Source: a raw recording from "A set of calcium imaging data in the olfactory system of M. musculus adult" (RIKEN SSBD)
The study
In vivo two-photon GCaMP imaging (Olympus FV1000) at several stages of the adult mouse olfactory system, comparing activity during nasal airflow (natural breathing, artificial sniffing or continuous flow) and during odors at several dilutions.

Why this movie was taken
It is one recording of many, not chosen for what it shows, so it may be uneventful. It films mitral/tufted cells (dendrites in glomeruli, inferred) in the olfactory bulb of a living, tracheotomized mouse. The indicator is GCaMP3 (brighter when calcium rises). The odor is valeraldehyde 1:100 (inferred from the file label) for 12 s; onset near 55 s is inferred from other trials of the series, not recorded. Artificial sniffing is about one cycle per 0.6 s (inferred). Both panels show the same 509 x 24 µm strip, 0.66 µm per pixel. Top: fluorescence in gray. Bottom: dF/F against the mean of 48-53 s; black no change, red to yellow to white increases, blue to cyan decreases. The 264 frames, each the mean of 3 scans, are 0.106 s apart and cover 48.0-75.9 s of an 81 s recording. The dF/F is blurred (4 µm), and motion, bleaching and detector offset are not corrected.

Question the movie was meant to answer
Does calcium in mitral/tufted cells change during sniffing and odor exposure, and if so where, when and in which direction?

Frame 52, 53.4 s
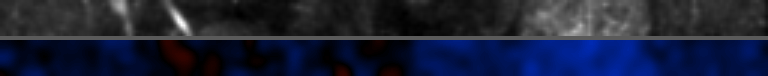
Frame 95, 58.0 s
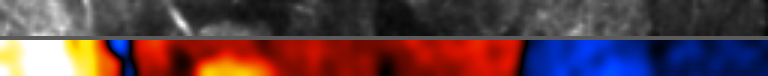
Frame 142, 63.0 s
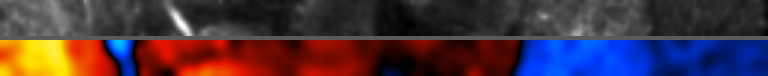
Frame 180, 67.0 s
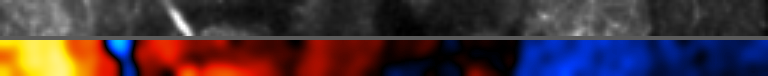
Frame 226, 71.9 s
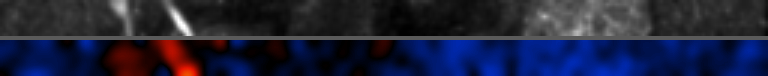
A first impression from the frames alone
One bright process fades about 1 s after its neighbours are excited and stays dim after odor offset. The frames show this process still distinct at 56.0 s, near baseline at 56.7 s and well below it from 57.5 s. It stays almost invisible through 67.1 s, when the tissue on both sides is above baseline. At 67.8 and 68.7 s it is still strongly reduced although the driven neuropil has lost most of its calcium, and it is back only by about 71 s. It therefore lags at both onset and offset, unlike the large tuft, whose crests recover near 67.3 s. Inference: a tonically active mitral/tufted cell with high resting calcium is silenced, by slow lateral inhibition or a lasting hyperpolarization that outlives the odor. The widened end loses most, so it may be a dendrite base or soma. Light from the excited neuropil around it would make the true loss larger than it looks. Local displacement out of focus is the main alternative. My summary notes the same fading in three other trials, which favors an odor-locked cause but would also fit odor-locked movement.

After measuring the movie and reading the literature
Odor dims a bright process, one second late
In 4 of 4 recordings of one spot in a mouse's smell center, an odor made the same bright, sniff-following nerve-cell process lose most of its calcium signal about a second after its neighbors lit up, and it began to recover about a second after they faded; the likeliest but untested reason is that the cell nearly stopped firing.

The decisive tests are missing: no structural label, depth stack, electrical recording, receptor block or odor-free trial. What follows is one process in one field, seen in 4 of 4 trials of one odor.

What is seen. In clean air the process follows the sniff, rippling by 12-14% in its shaft and 5-7% at its widened end. Odor lights the neuropil at 55.1-55.3 s. The process begins to fade 0.7-1.2 s later, ends at about 0.12-0.20 of its former contrast at the end and 0.21-0.29 in the shaft, and loses its rhythm. Unsubtracted, the end still loses roughly half or more. Recovery starts 0.7-1.0 s after the neuropil is half down and is nearly complete by 71 s. The observation is confirmed in 4 of 4.

Could movement or processing do it? A slow drift of up to 1 um recurs in all four trials, which counts against my reading. But it grows mainly after the fade and mostly does not reverse at recovery. A 1 um shift costs at most a quarter of the signal, and blur strong enough to copy the fade would widen the shaft, whereas the residue narrows. In trial 22 a neighboring process stays at or above baseline while this one fades, though it dips too, and it fades fully in the other three trials. The large tuft also dims by about a fifth. A local shift in depth remains possible. Averaging is far finer than the lag.

What is inferred. Suppressed firing in a tonically active cell fits best: calcium drains at near the neuropil's decay rate, more slowly in the thicker end. Inhibition and loss of excitation cannot be told apart. The first reader's lasting hyperpolarization is not needed: the silent window is about 12 s, roughly the odor's nominal length, shifted about 1 s late, then slow refilling.

What is new. PMC3578271 already reports continuously active bulb neurons whose spiking and calcium fall slowly during odor, and PMC8059884 reports suppressed mitral/tufted signals. Only the timing at both edges of a long odor, in one process, is left. The source paper could not be found, so its authors may have shown this. The neighbor's escape onto a rhythm-free plateau in trial 22 is intriguing, but happened in 1 of 4 trials and began before odor.

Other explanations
(a) Odor-locked displacement: about 6%. Against: shifting the baseline image by up to 1 um loses at most 13% of the end and 24% of the shaft; 2 um loses at most 27% and 48%; about 4 um would be needed. Blur strong enough to mimic the loss (about 6-8 um) widens the shaft to sigma 3.7-3.8 um, but the residue narrows to 1.6 um within 0.4 um of its place. Drift grows over 57-66 s, after the fade, and mostly does not reverse at recovery. For: it recurs in 4 of 4 trials; local depth shift cannot be tested; blur is only a proxy for depth; 20-frame averages hide fast motion; one small spot changes contrast.
(b) Neuropil over-subtraction: under 2% (unsubtracted loss).
(c) Bleaching, saturation, absorption or shared dimming as the main cause: about 4%. The process returns to or above baseline; no black-clipped pixels in its region. For: the tuft dims about 20% and stays 8-11% low afterwards, and a few tuft pixels pass the below-0.6 test.
(d) Within suppression, recruited inhibition versus withdrawn tonic excitation: about even and untested.
(e) Depolarization block: about 3%; it should leave calcium high (established knowledge).

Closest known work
Nearest: PMC3578271 (opened). In vivo mouse juxtaglomerular 'INHIBITED' neurons (12% of responders) are continuously active; odor cuts spiking (7 of 7 tested, median 88%) and calcium falls with a slow onset. Same: tonic activity, odor-locked calcium loss, slow onset. Different: cell bodies, 2 s odor, firing rapidly resumes, and 4 of 7 rebound. Left as new here: only the timing at both edges of a 12 s odor in one process, with loss and return of its sniff rhythm.
PMC8059884 (opened): suppressed mitral/tufted calcium usually accompanies reduced glutamate input; glomerular averages, shorter odor.
PMC11908152 (opened in part): higher excitation goes with more suppression in subsets of mitral/tufted glomeruli; no single process or lag seen.
PMC4801895 (opened in part): optogenetic self- and surround inhibition over tens to hundreds of ms, faster than here.
PMC4219419, PMC3610170, PMC8275716, PMC6030445, PMC6620393: opened in part; no matching time course in the passages read.

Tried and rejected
Measured displacement and over-subtraction rejected as main causes; local depth shift not excluded. Excitation before the fall not claimed: 0-2.3 SD. First-order fits are approximate: joint and separate fits differ by about 0.2 s in start times, and recovery is slower than the fall (end 1.2-1.5 versus 0.74-0.94 s). First motion script failed.
Processing: averaging 3 scans gives 0.106 s frames, while the lags span about 7-11 frames, so averaging cannot create them. The dF/F map and its blur were not used. Contrast limits and unknown offset can bias fractions, but a constant offset cancels in the subtracted contrast. The excerpt (48-76 of 81 s) covers fade and recovery; behavior outside it is unknown. A single plane cannot separate brightness from depth. Odor times are inferred, so lags are against neuropil, not the valve.

